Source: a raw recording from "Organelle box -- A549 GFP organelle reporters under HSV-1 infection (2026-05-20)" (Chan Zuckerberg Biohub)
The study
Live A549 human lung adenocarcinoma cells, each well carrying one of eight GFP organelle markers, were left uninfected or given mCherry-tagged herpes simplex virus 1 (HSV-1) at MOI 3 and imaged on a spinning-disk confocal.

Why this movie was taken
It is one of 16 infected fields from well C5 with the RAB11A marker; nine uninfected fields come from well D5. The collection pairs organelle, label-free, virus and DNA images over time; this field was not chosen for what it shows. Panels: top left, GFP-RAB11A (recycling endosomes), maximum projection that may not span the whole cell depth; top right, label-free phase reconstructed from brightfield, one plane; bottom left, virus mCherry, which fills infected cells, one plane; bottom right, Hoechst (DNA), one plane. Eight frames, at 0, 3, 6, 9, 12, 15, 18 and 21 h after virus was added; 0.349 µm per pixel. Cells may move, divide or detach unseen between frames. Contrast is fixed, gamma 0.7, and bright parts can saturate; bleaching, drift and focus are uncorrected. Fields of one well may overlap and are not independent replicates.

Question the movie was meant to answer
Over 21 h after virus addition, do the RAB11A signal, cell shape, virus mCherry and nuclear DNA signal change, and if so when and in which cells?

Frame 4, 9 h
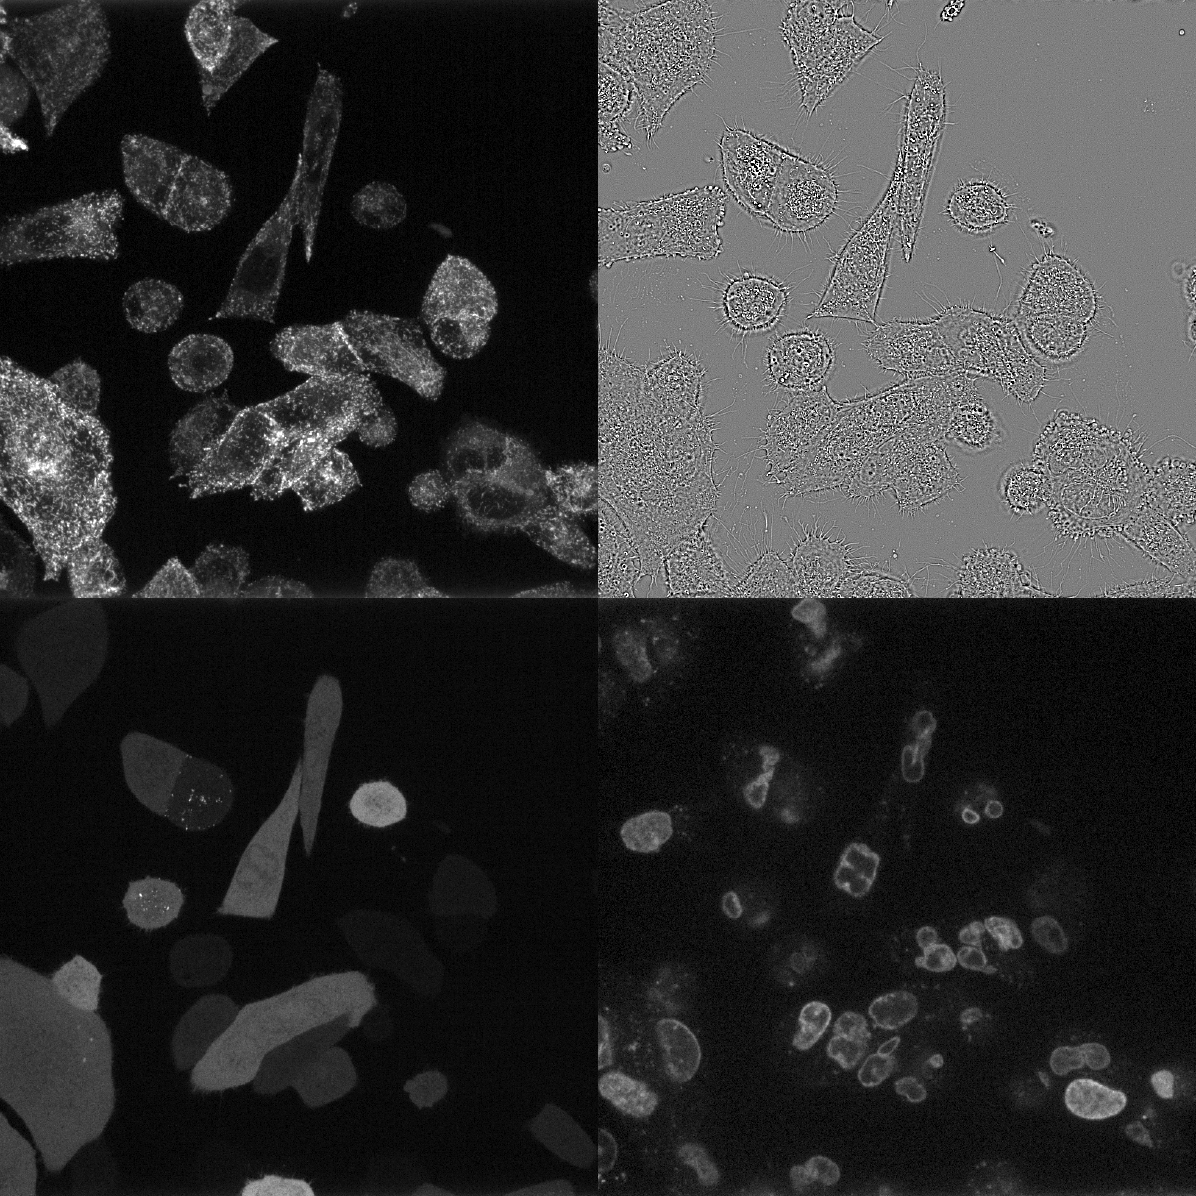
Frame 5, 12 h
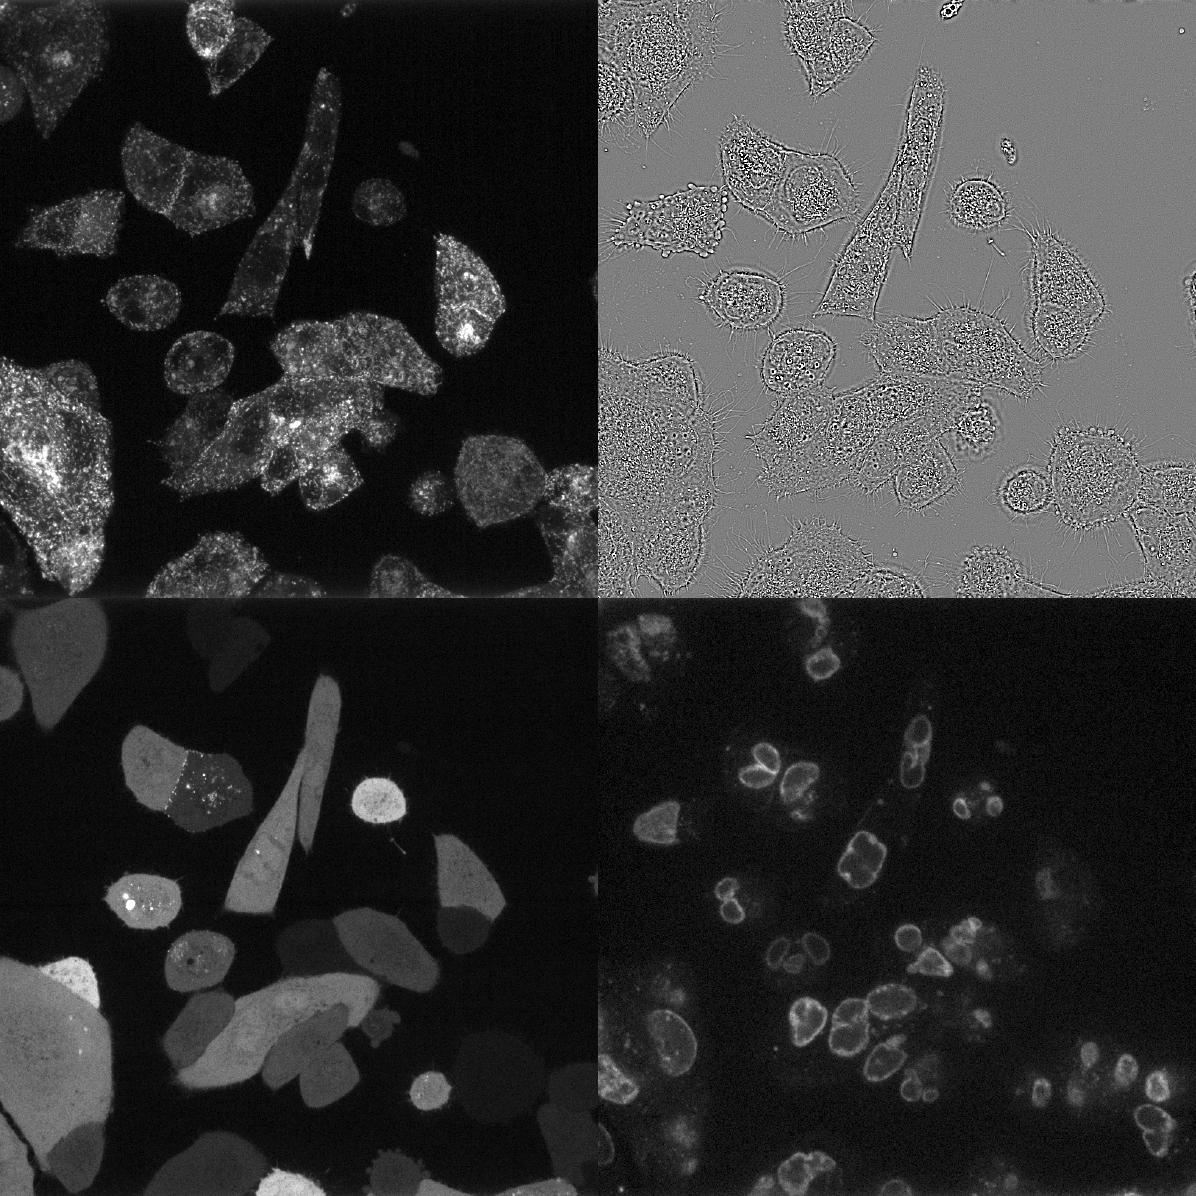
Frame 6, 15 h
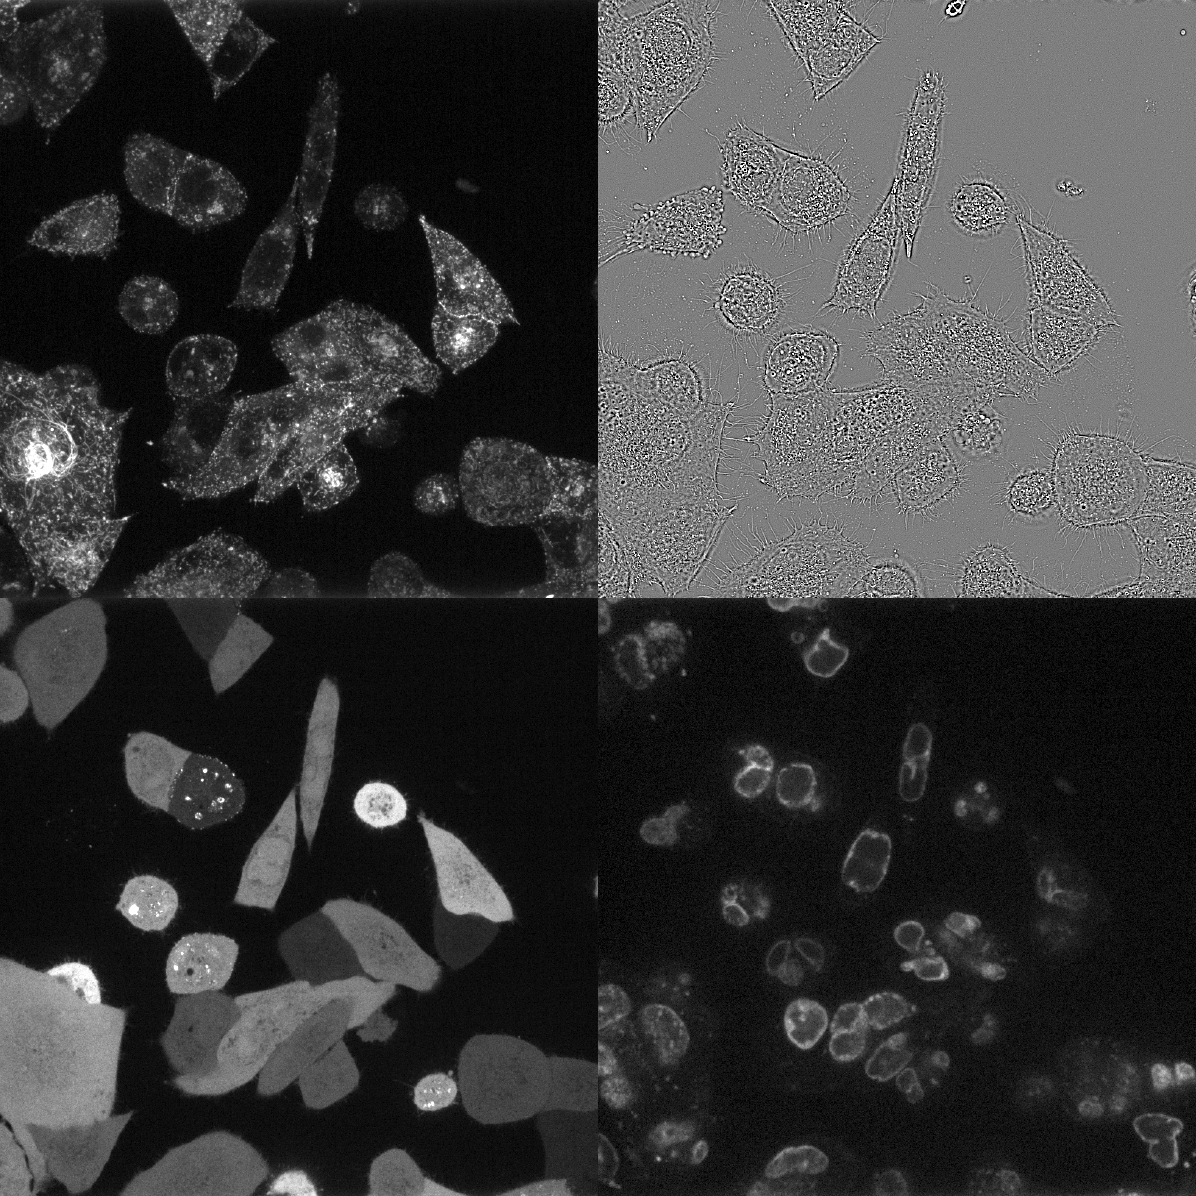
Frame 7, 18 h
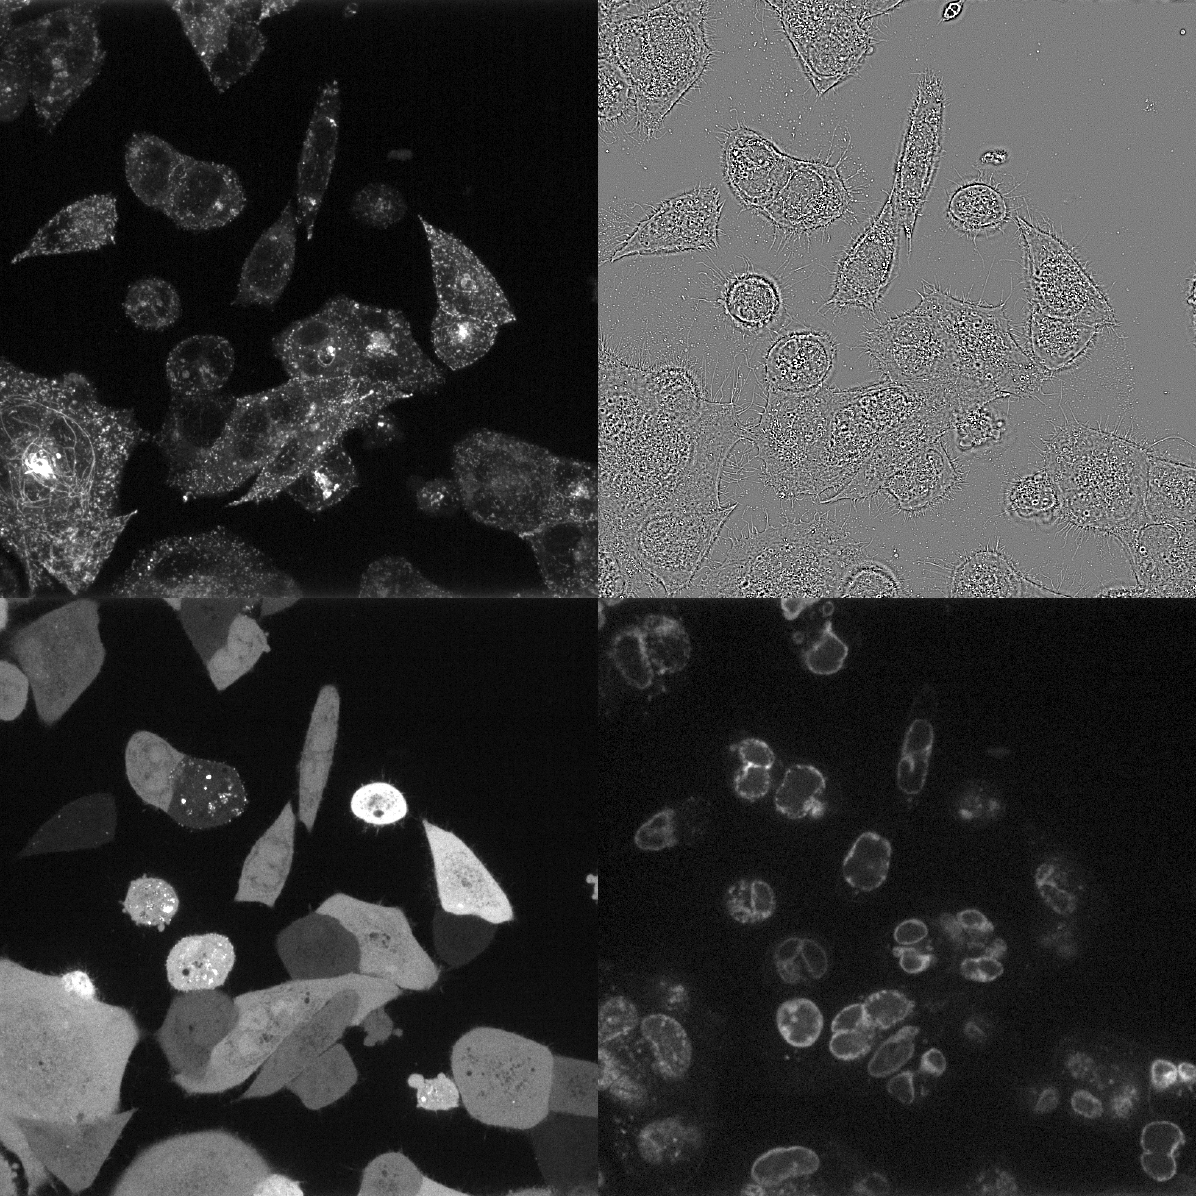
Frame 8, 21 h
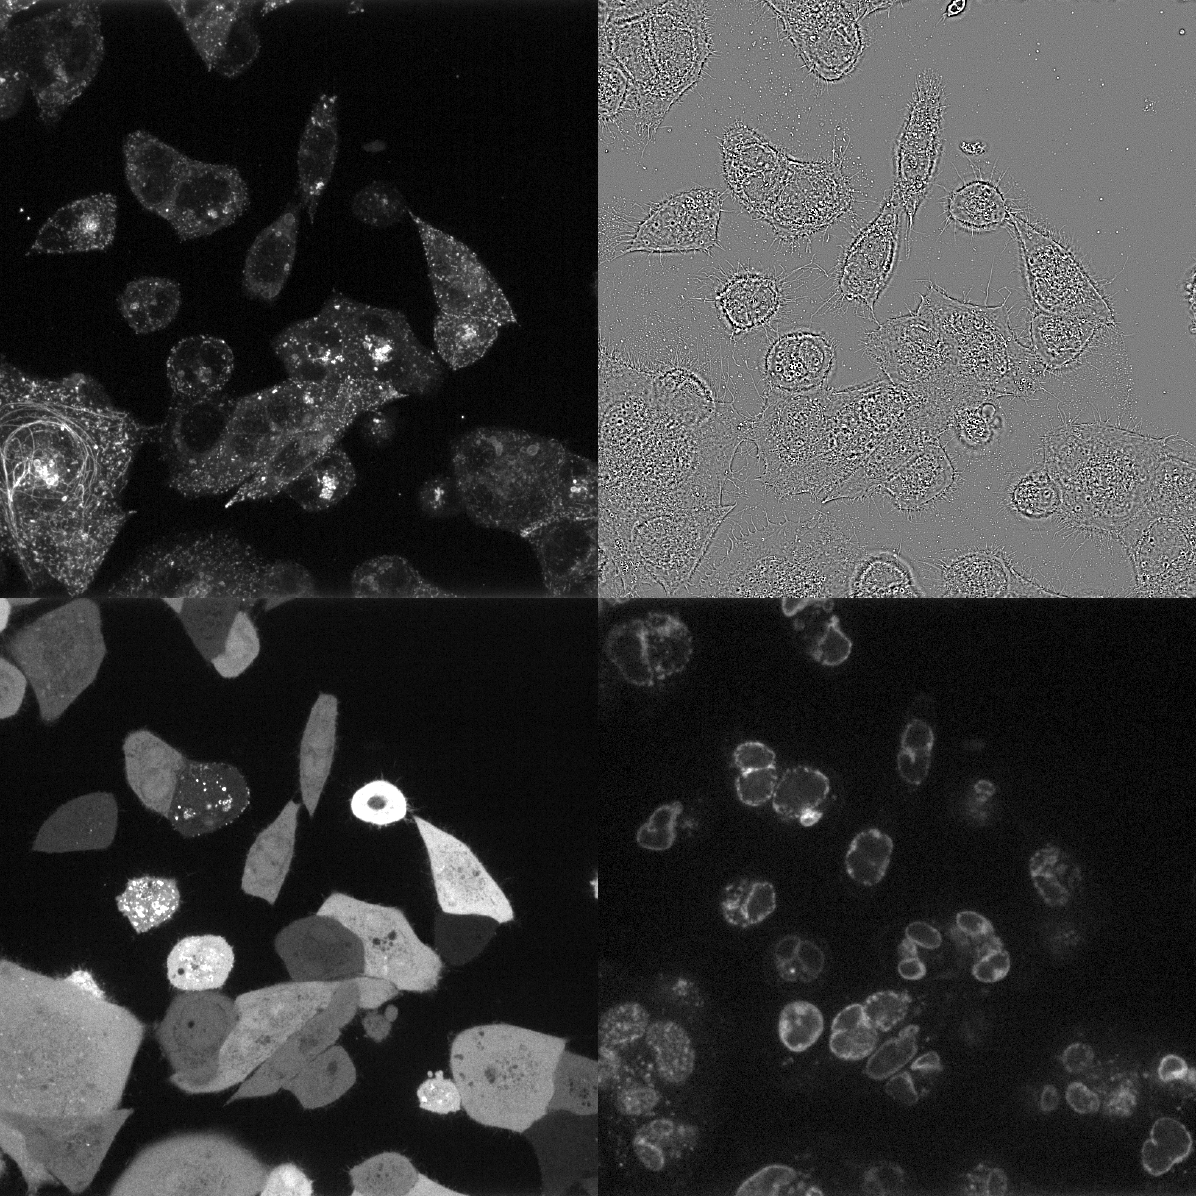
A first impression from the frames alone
RAB11A membrane changes from a cluster to a focus with strands, then to long thick arcs in one infected cell. Seen: a broad RAB11A cluster at 12 h becomes an intense juxtanuclear focus with curved strands at 15 h, wider arcs at 18 h, and thick arcs around a looser, fragmented focus at 21 h. No other cell in the field shows this. Known: recycling endosomes travel on microtubules, RAB11A carriers form long tubules when fission fails, and HSV-1 can dismantle microtubules. Inference: recycling membrane may be drawn along a coiled or circumferential microtubule array, perhaps one shared by several nuclei in a fused cell. Alternatively, the tubules lengthen because scission is blocked. The stepwise order, with the focus first and the arcs later while the focus loosens, suggests outward redistribution from a hub rather than simple collapse.

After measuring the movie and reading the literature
One infected cell grows giant looping RAB11A filaments
In one herpes-infected lung cell, which also carried the brightest recycling-membrane marker of all the cells measured, long curved filaments appeared around the nuclei by 15 hours and were far longer by 21 hours than in any other cell of the six movies opened; the cause is untested.

What cannot be tested comes first: there is no tubulin, centrosome or tubule marker, no z-stack and no GFP-only control, so neither the nature of the strands nor their cause can be settled. One test went against a viral reading: before the loops appear, this cell holds the two brightest GFP-RAB11A territories of 226.

RAB11A marks recycling endosomes, which normally gather near the centrosome and send carriers along microtubules. In the large cell at the lower left, a broad RAB11A cluster at 9-12 h becomes an intense focus with fine curved strands at 15 h, wider loops at 18 h and bundled arcs around the nuclei at 21 h. This is 1 cell, in 1 of 6 movies. At 21 h a line filter traces 193 px in it, against at most 57 px in 272 other nuclear territories, 149 infected and 123 uninfected. At 15 and 18 h (35 and 83 px) it does not beat the filter's background, which reaches 65 and 82 px in another infected field; those frames rest on the eye. Drift is negligible from 15 h and frames are not repeated. The maximum projection could join strands from different depths into longer loops, but would not create them.

The first reader's sequence is only partly upheld. Brightest focus and first strands share one 3 h gap. Later the focus falls 17% and the regional mean 11%, with saturation and uncorrected bleaching, and line signal increases at all distances from the focus. Outward redistribution is therefore not shown. Short fine filaments occur in other infected cells and in uninfected D5_4.

The cell is infected and contains several nuclei; fusion is inferred. Neither infection nor several nuclei is enough, because other cells with either lack loops. High marker level is not excluded: 26 comparably bright territories at 21 h lack long traces, but none matches the target's brightest ones.

The best explanation, inferred, is RAB11A membrane or carriers lying along curved microtubules. The nearest paper opened, PMC8262985, shows long recycling tubules in HSV-1-infected cells after CHMP4C loss. PMC2882321 shows bundles around the nucleus with mutant ICP0, but dispersed microtubules with wild-type virus, which speaks against this reading. What is left as new is live looping RAB11A strands in one cell. Next: the unopened fields, their z-stacks, and the archive's MAP4 wells.

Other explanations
Rivals for the cause:
- High GFP-RAB11A alone, or with infection: about 35%. For: brightest of 226 territories at 12 h; bright uninfected D5_4 cells have short filaments. Against: none of 18 uninfected and 8 other infected territories at least as bright as the target's dimmest one at 21 h has a trace of 60 px; brightness and trace length correlate only weakly elsewhere (r = 0.21-0.27). No control matches the target's brightest territories.
- Infection itself: about 35%; no repeat in the other infected cells counted.
- Multinucleation: insufficient alone. C5_9 infected cells and a D5_4 uninfected cell with clustered nuclei lack loops; the C5_3 example there may be two touching cells.

Rivals for what the strands are:
- Non-endosomal filament (e.g. vimentin cage): about 15%, untestable here.
- Folded membrane or overlapping edges: about 10%. No matching edges in mCherry or phase, but these are single planes.
- Projection placing strands from different depths together: could make them look like longer, coiled or joined loops, and could affect apparent nuclear crossing; it would not by itself create the strands.
- Drift, splicing or display: about 3%.
- Outward redistribution from the hub: not shown; see the ridge and focus numbers.

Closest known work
Nearest: PMC8262985 (opened). HSV-1 uses recycling membranes for its envelope; after CHMP4C depletion about 25% of infected HeLa cells show long thin transferrin-receptor tubules from the centrosome region outward, with central accumulation. Same: long recycling tubules beside a juxtanuclear cluster in infected cells. Differs: requires CHMP4C loss; radial, fixed, CD71. Left as new: RAB11A loops around nuclei, developing over hours in one live infected cell without an added fission block.
- PMC2882321 (opened): RING-mutant ICP0 bundles microtubules around the nucleus, while wild-type HSV-1 disperses microtubules. Same geometry; different label. The wild-type result speaks against an intact late microtubule array.
- PMC11760598 (opened in part): Rab10 tubular endosomes in cytomegalovirus infection; other virus and Rab.
- PMC9124743 (opened in part): coronavirus compacts the Rab11 compartment; no loops in the passages read.
- PMC7948492, PMC8113518, PMC8353527, PMC5412567, PMC5179261 (not opened; abstracts): recycling tubules form with MICAL-L proteins or lengthen when fission fails.
The paper on Rab5/Rab11 endocytic tubules in HSV-1 envelopment was searched by title and not found.

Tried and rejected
- Permissive ridge filter: marked edges and rows of puncta everywhere; dropped.
- First strict version returned no output; rewritten and run on all 48 frames.
- The strict filter misses most of the arcs visible at 15 h (35 px traced), so its nulls exclude only very long continuous arcs, not fine filaments. Its background reaches 82 px.
- Multinucleation as a sufficient cause: counterexamples.
- Brightness as a sufficient cause: not settled.
- My first report misnamed the field of the 82 px trace; it is C5_3, not C5_4.

